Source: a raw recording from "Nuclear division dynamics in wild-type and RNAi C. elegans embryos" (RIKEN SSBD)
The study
A collection of 3D time-lapse DIC recordings of early C. elegans embryos, either wild type (N2) or with one gene silenced by RNAi, made to measure nuclear division dynamics.

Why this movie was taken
It is one recording of many, not chosen for what it shows, and may be uneventful. One embryo is filmed after RNAi of T26G10.1; the collection has another recording of the same RNAi and wild-type recordings for comparison. Imaging is label-free DIC: there is no fluorescent marker, and grey levels reflect optical relief, not any molecule. The six panels are six focal planes of the same embryo, 3.5 µm apart, in reading order, so a nucleus can pass from one panel to the next; they are not successive times. There are 179 frames, 40 s apart, from 0 to 118.7 min, at 0.158 µm per pixel. Time since fertilisation is not recorded and anterior is not marked. Frames were shrunk and each divided by its median brightness, so overall brightness changes cannot be interpreted. Black frames (21) are missing data. Events between planes or between frames can be missed.

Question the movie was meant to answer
When and where do nuclei divide in the early embryo after this gene is silenced, and does this differ from wild type?

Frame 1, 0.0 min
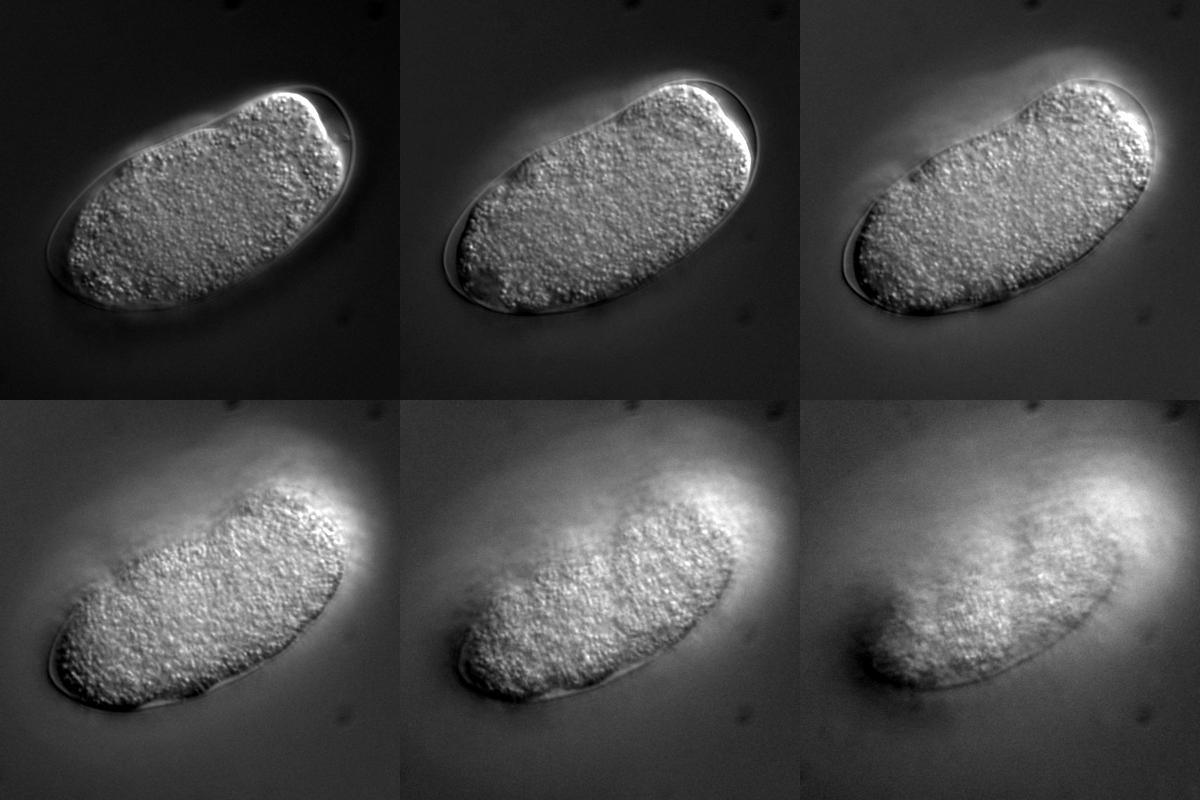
This is a one-cell *C. elegans* embryo, a zygote packed with yolk and lipid granules inside its eggshell. Normally, the egg completes meiosis after fertilisation, and egg and sperm pronuclei form near opposite ends. The sperm-derived centrosomes help set the posterior pole, where PAR proteins and actomyosin flow polarise the cortex. The pronuclei then meet, and a posteriorly displaced spindle divides the zygote into a larger AB and a smaller P1, which later divide asynchronously. T26G10.1 is predicted to encode a DEAD-box RNA helicase related to yeast Rrp3 and human DDX47, which act in ribosomal RNA processing. Its silencing tests whether nuclear division timing or position depends on it, although maternal ribosomes could mask an early effect.

The zygote has not yet divided: granules fill it without an internal cell boundary, and no large, smooth pronucleus is clear in any plane. A small granule-poor patch lies against the cortex at one end in the second plane; it could be a forming pronucleus or cleared cytoplasm around meiotic or sperm-derived structures. The surface dips along one flank and the opposite end is blunt, drawn away from the shell, suggesting cortical contractility. The stage is therefore probably late meiosis or early pronuclear formation, with polarity still unassigned.

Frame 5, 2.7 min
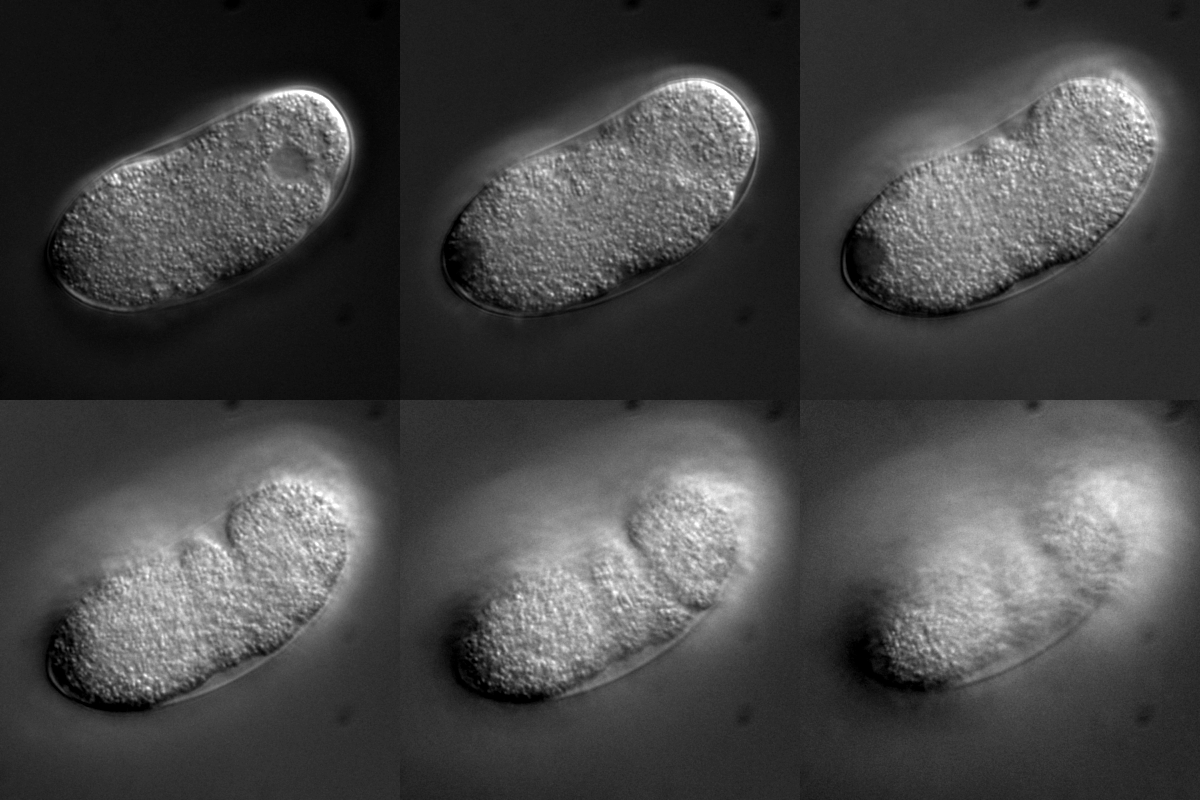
The zygote has finished or is finishing meiosis and is assembling pronuclei while its actomyosin cortex contracts. At the formerly blunt end, a granule-free patch appears near the cortex by 0.7 min and becomes a distinct, round pronucleus by 2.7 min, as its envelope presumably imports protein and swells. The patch at the opposite end has also persisted, enlarged and stayed against the cortex, which favours a second pronucleus and makes the earlier late-meiosis reading less likely.

The cortex first pinches one flank near the blunt end. Between 1.3 and 2.7 min that fold deepens, and a second one forms nearer mid-length, leaving a bulge between them. These are probably ruffles and an early pseudocleavage furrow, not cytokinesis, since no spindle is visible. In wild type, ruffling marks the anterior while the posterior smooths around the sperm centrosomes, so the smooth end is probably posterior, with the sperm pronucleus. Nothing here yet points to an RNAi defect.

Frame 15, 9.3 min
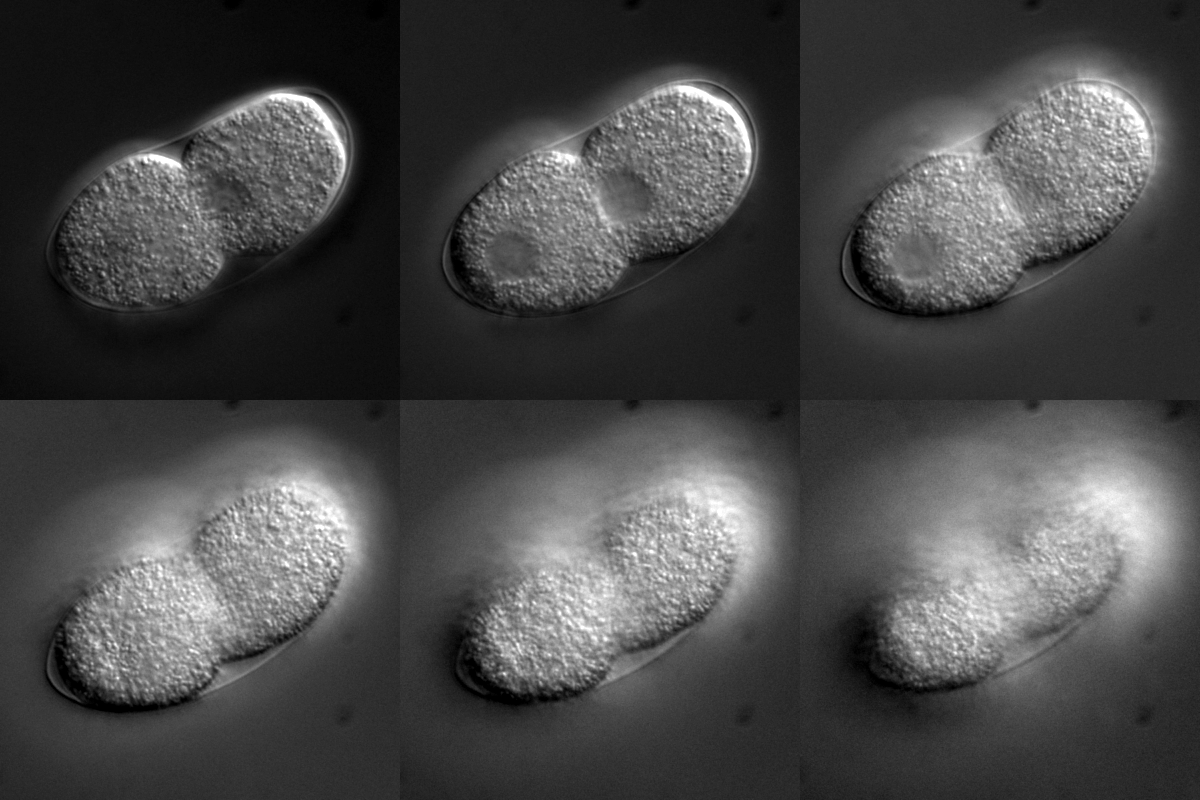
The zygote is in pseudocleavage, and its maternal pronucleus is travelling toward the sperm pronucleus. From 4.0 to 6.0 min the anterior folds resolve while one deep furrow encircles the middle, probably where contractile anterior actomyosin meets the relaxed posterior cortex. It looks like cytokinesis, but both pronuclei persist on either side without a spindle, and a granular bridge still links the halves. By 9.3 min the boundary looks softer in the deeper planes, perhaps the start of relaxation.

The presumed maternal pronucleus first drifts slowly from the anterior end, then moves faster after 8.0 min and reaches the furrow. In wild type, sperm-centrosome microtubules and dynein pull it posteriorly, which fits this acceleration. The opposite pronucleus has left the posterior cortex and moved inward, perhaps pushed or pulled by its asters. Both have enlarged, supporting the earlier pronuclear and axis assignments. Polarisation and migration look broadly normal after this RNAi.

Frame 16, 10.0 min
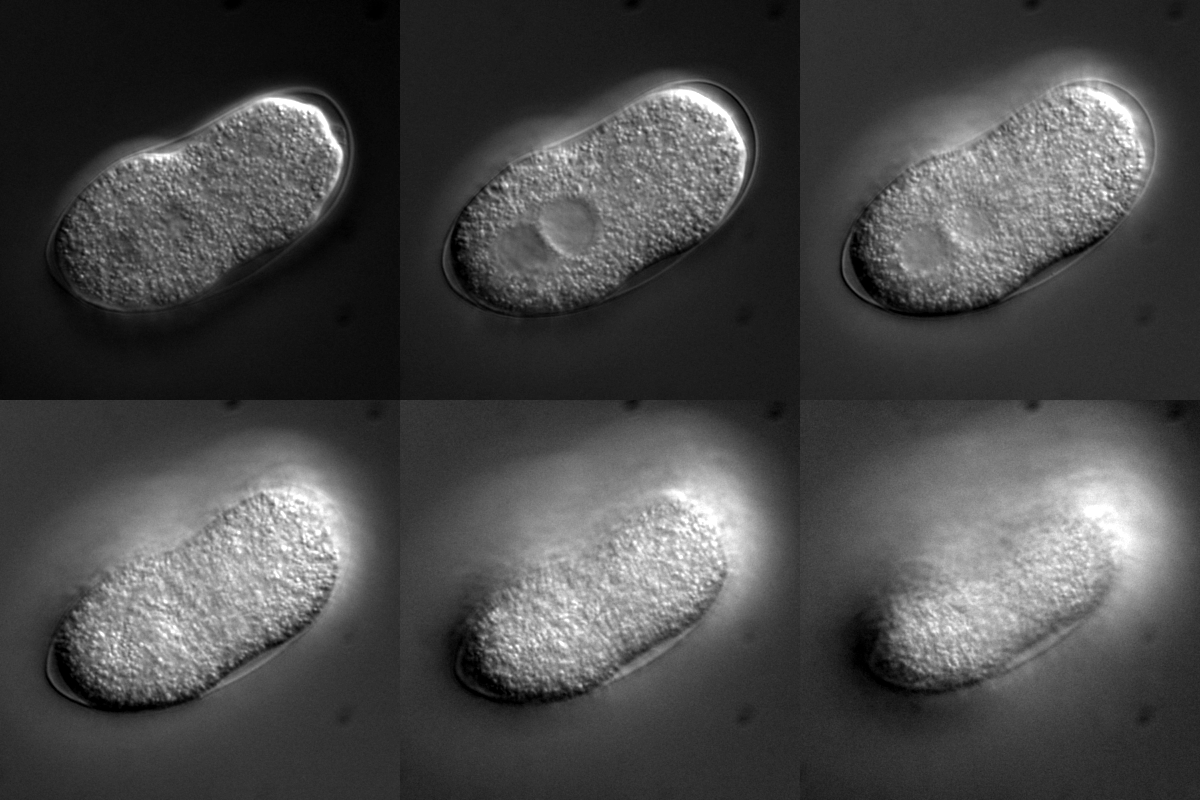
The maternal pronucleus has completed its run, and the two pronuclei now meet in the posterior half. In 40 s it travels roughly 10 µm from the furrow to lie against the sperm pronucleus, which moves less than 2 µm. That asymmetry fits the known mechanism, in which dynein on the maternal pronucleus walks along microtubules from the sperm centrosomes; the motors and asters themselves are not resolved here. Both pronuclei remain round and separate, so their envelopes are probably still intact and mitosis has not begun visibly.

The pseudocleavage furrow relaxes almost completely over the same interval, leaving shallow dents on both flanks and a continuous granular cytoplasm. This reversal confirms that the deep constriction was not cytokinesis, and probably reflects falling actomyosin contractility as polarity establishment ends. Meeting nearer the posterior is typical of wild type, so this RNAi shows no evident migration defect. Centration and rotation of the pronuclear–centrosome complex would normally follow.

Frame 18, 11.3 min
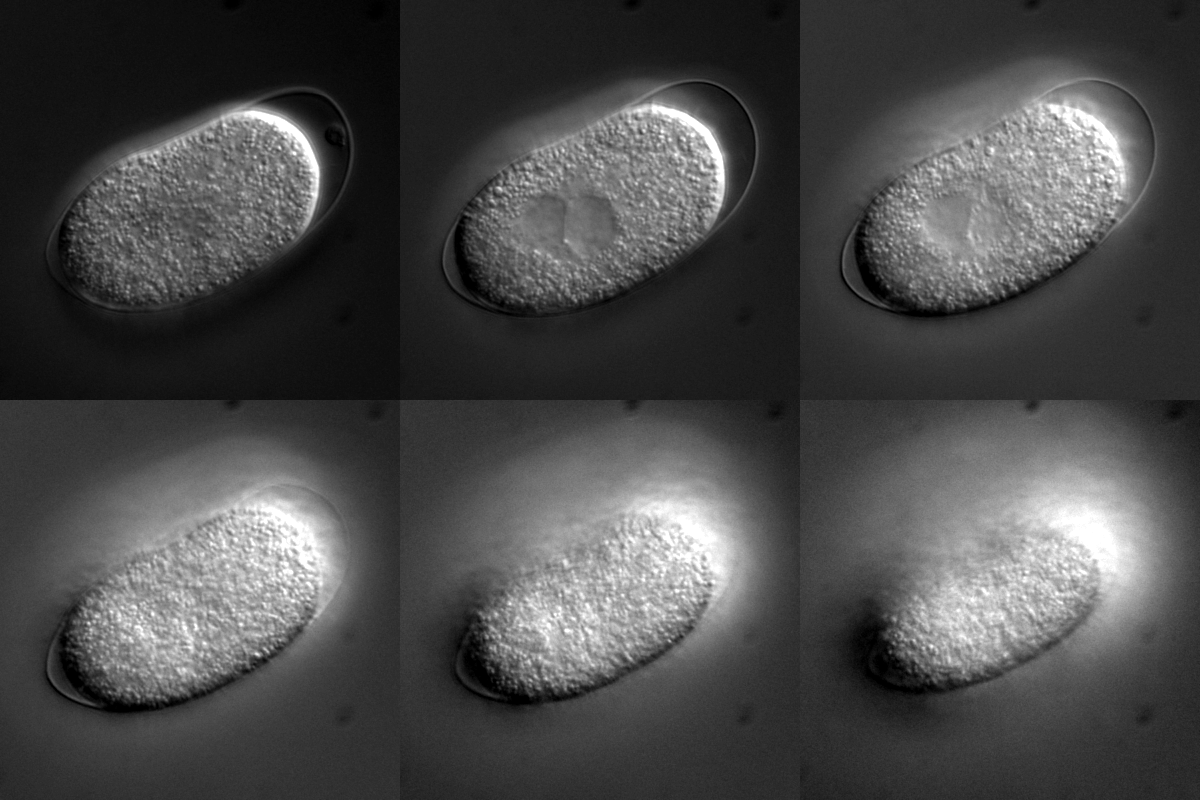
The two pronuclei have pressed together into one complex and are starting to move toward the cell centre. Their rounded sides have flattened against each other along a sharp seam, and the pair has shifted a few micrometres anteriorly, although it remains slightly posterior of centre. In wild type, microtubules and dynein centre and rotate this complex with its centrosomes, which usually lie at the ends of the seam. Here the seam still runs mostly across the long axis, so rotation is probably incomplete. The persistent seam suggests that envelope remains between the pronuclei; no spindle is visible.

The zygote has also become shorter and rounder. Its last furrow dents smooth out, and its anterior surface withdraws from the eggshell, probably as residual cortical tension redistributes. This shortening accounts for part of the apparent centring. A small round body in the new anterior space is probably a polar body, supporting the axis assignment. Pronuclear joining still looks normal after RNAi.

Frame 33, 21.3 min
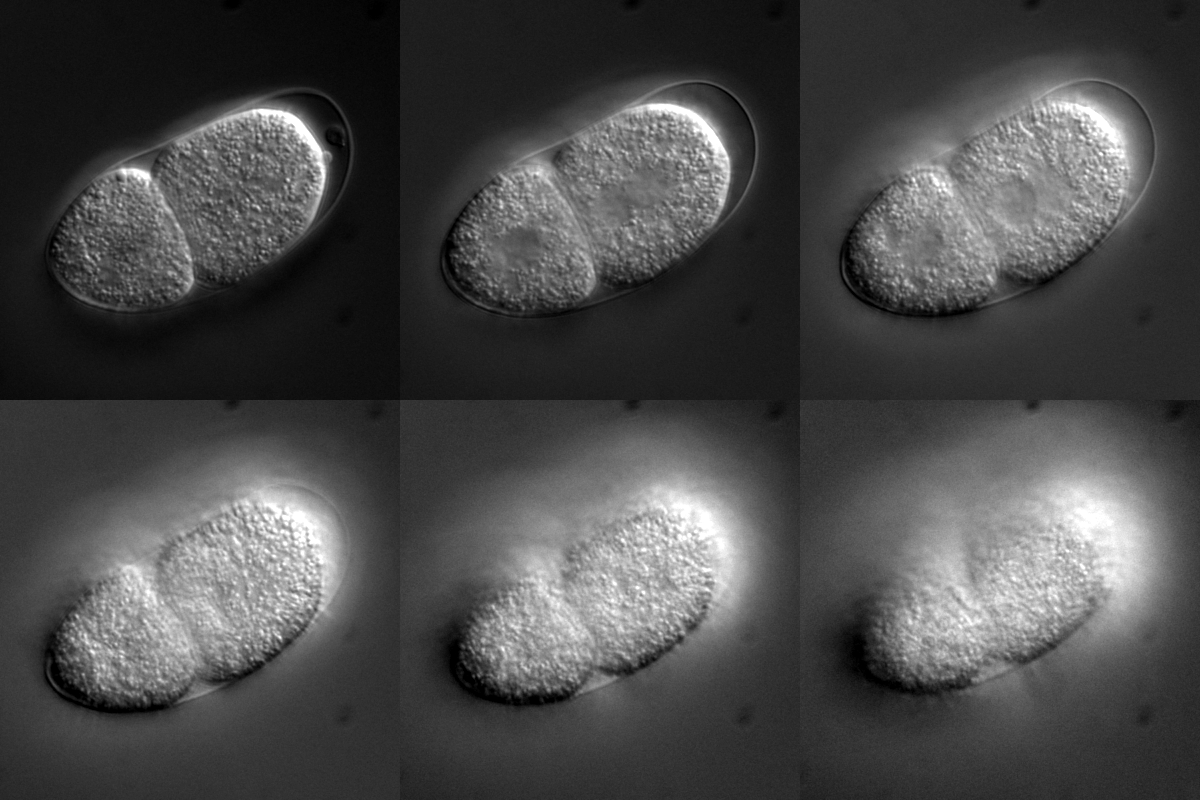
The zygote has completed its first mitosis and divided into a larger anterior AB and a smaller posterior P1, which supports the earlier axis assignment. Between 11.3 and 13.3 min the joined pronuclei turn near the centre until their seam lies roughly along the long axis, as expected when microtubules and dynein rotate the centrosomes into line with the future spindle. Their outline fades by 14.7 min, probably as the envelopes break down, and at 16.0 min an elongated granule-poor zone reaches into the posterior half, consistent with a spindle and its asters. In wild type, stronger posterior cortical pulling, set by PAR polarity and exerted through dynein, displaces the spindle and so places the furrow off-centre. The unequal outcome suggests that this worked here.

The furrow first dents the surface at 17.3 min and is deep by 18.7 min, and by 19.3–20.0 min a complete-looking boundary separates the daughters. P1 now fills the former posterior gap in the shell. By 21.3 min smooth clearings in both cells suggest re-forming nuclei, with AB's close to the new boundary. Through this first division, RNAi shows no obvious defect.

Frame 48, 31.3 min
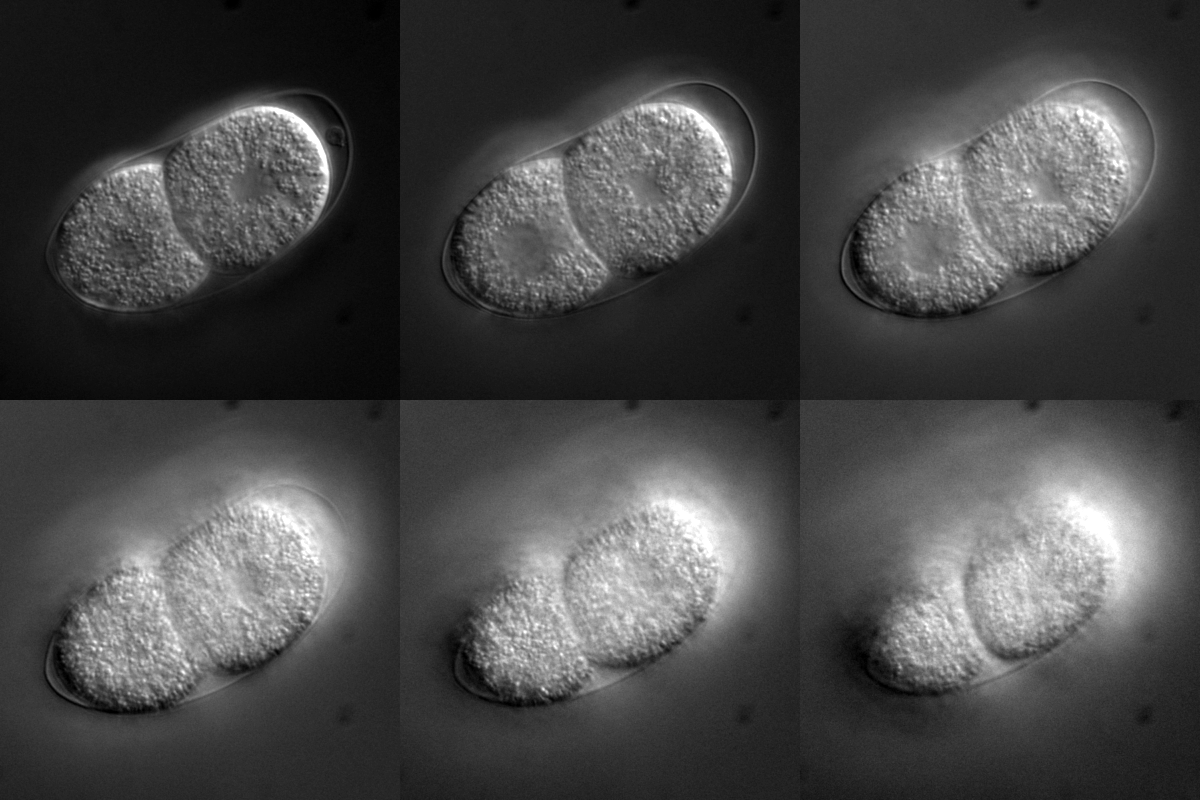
AB has entered its second mitosis while P1 lags, so the two daughters are now on separate cell-cycle clocks. The re-formed nuclei first go through interphase: AB's nucleus leaves the new boundary for the cell centre by 24.7 min, and both are large and round by 26.7 min, probably swelling by nuclear import. AB's nuclear edge softens by 29.3 min; by 31.3 min only an irregular granule-poor patch with faint streaks remains across several planes, suggesting envelope breakdown and spindle assembly. P1 still has a rounded nuclear clearing, though its edge is also softening.

In wild type, AB leads by about two minutes, partly through its PAR-dependent PLK-1 enrichment and slower P1 checkpoint timing. AB also rounds and bulges into P1, consistent with higher cortical tension. P1's nucleus shifts from the posterior toward the cell centre between 24.7 and 28.0 min, perhaps drawn by centrosomal microtubules, although rotation cannot be resolved. The order of divisions looks normal after RNAi.

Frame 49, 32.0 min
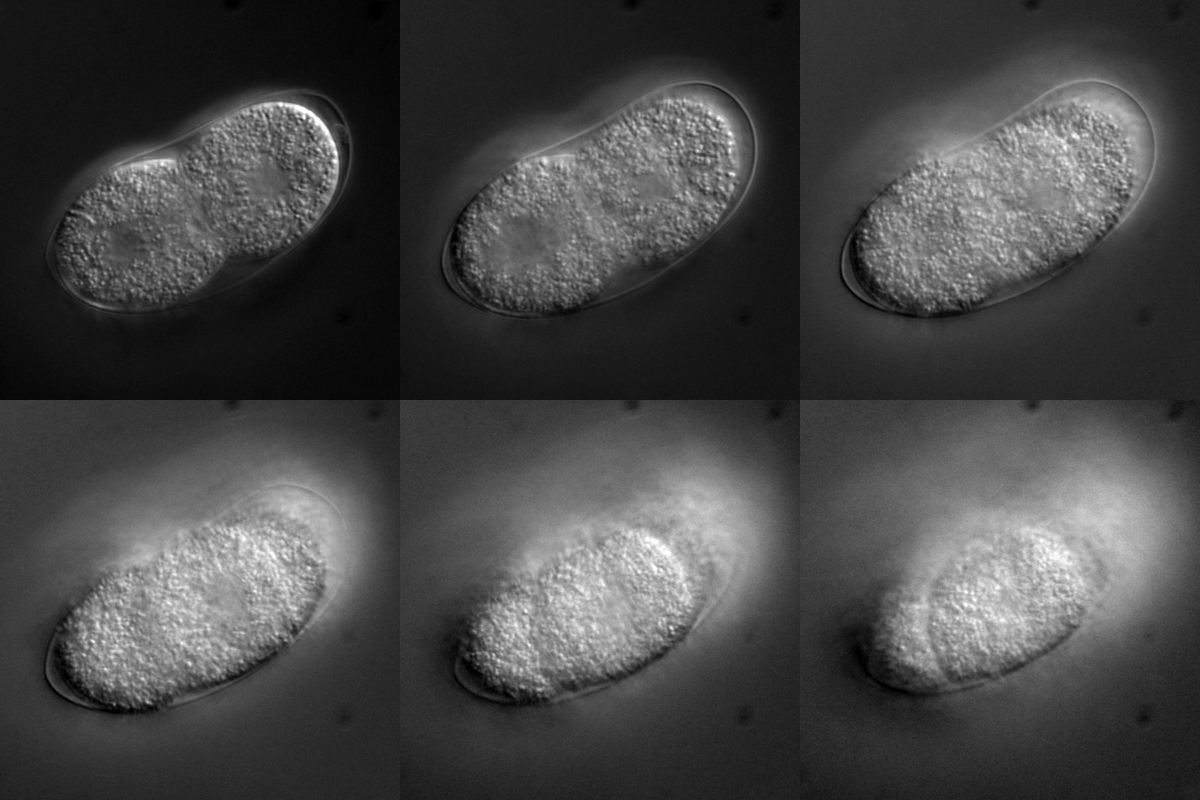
AB is probably entering anaphase, and as it lengthens obliquely through the depth of the embryo it slides past P1. Within 40 s AB's shallow part pushes forward into the anterior gap while its deep part moves several micrometres posteriorly over P1. P1 shifts the other way: it spreads anteriorly in the shallowest plane, shrinks in the deepest, and its nuclear clearing, still visible in the first two planes, is lost from the third. The cells have not fused. Their boundary is now tilted, so it blurs in the middle planes but stays sharp in the deepest.

In wild type, AB's spindle first lies across the long axis, then skews as it elongates inside the confining shell, leaving ABp on the future dorsal side. That would make the deep side dorsal here. Granule-poor patches across several planes fit a tilted spindle, but separated chromosomes and a furrow are not visible. P1 still appears to lag, so RNAi shows no obvious defect.

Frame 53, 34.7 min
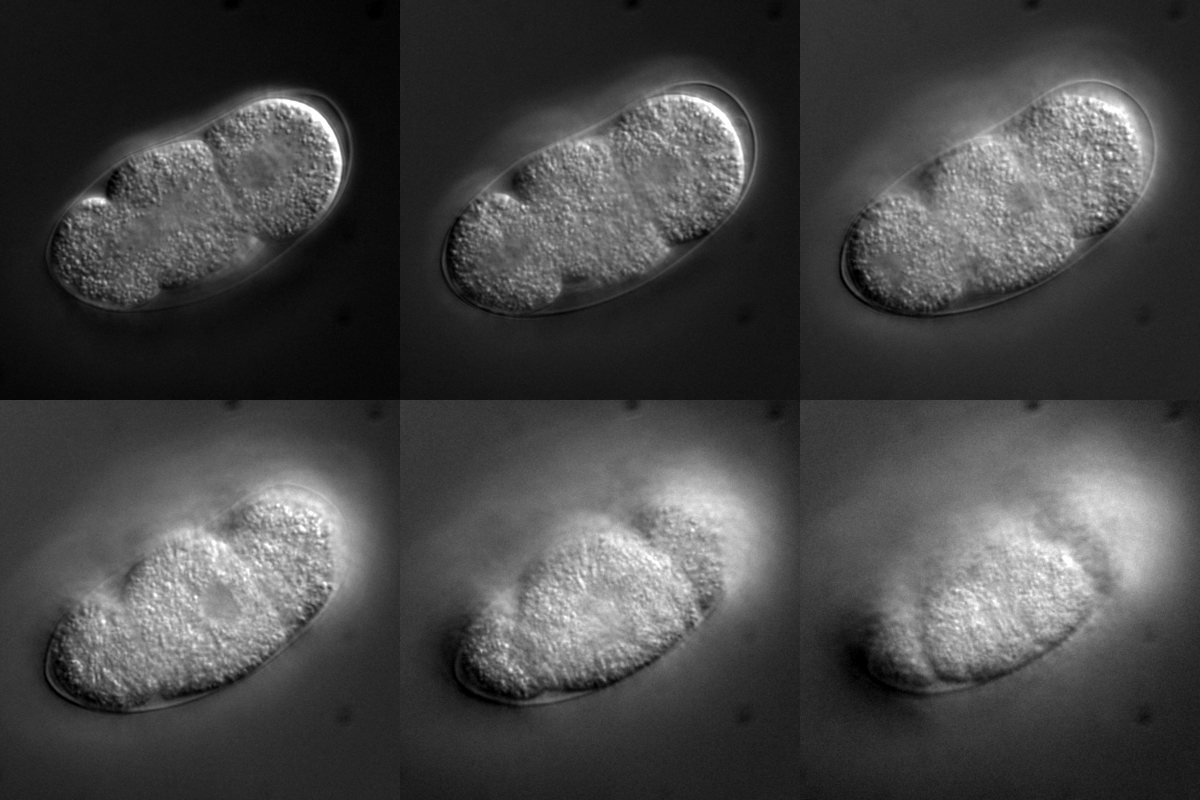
AB has divided into ABa and ABp, and P1 is now in cytokinesis, bringing the embryo close to four cells. From 32.7 to 34.0 min a sharp boundary separates the anterior ABa from the deep, central ABp. By 34.7 min smooth clearings in both suggest re-forming nuclei. This confirms that AB's oblique stretching at 32.0 min was spindle elongation through the depth of the embryo.

P1's round clearing becomes a granule-poor band along the long axis at 33.3–34.0 min, consistent with a rotated spindle in anaphase. At 34.7 min furrows indent both flanks toward the posterior, marking off a larger EMS from a smaller P2, though a granule-poor bridge still joins them. PAR-dependent posterior pulling probably displaced this spindle, as in the zygote.

EMS lying opposite ABp supports the deep side as dorsal. P1 furrows roughly two minutes after AB, a lag close to wild type, so this RNAi still shows no clear division defect.

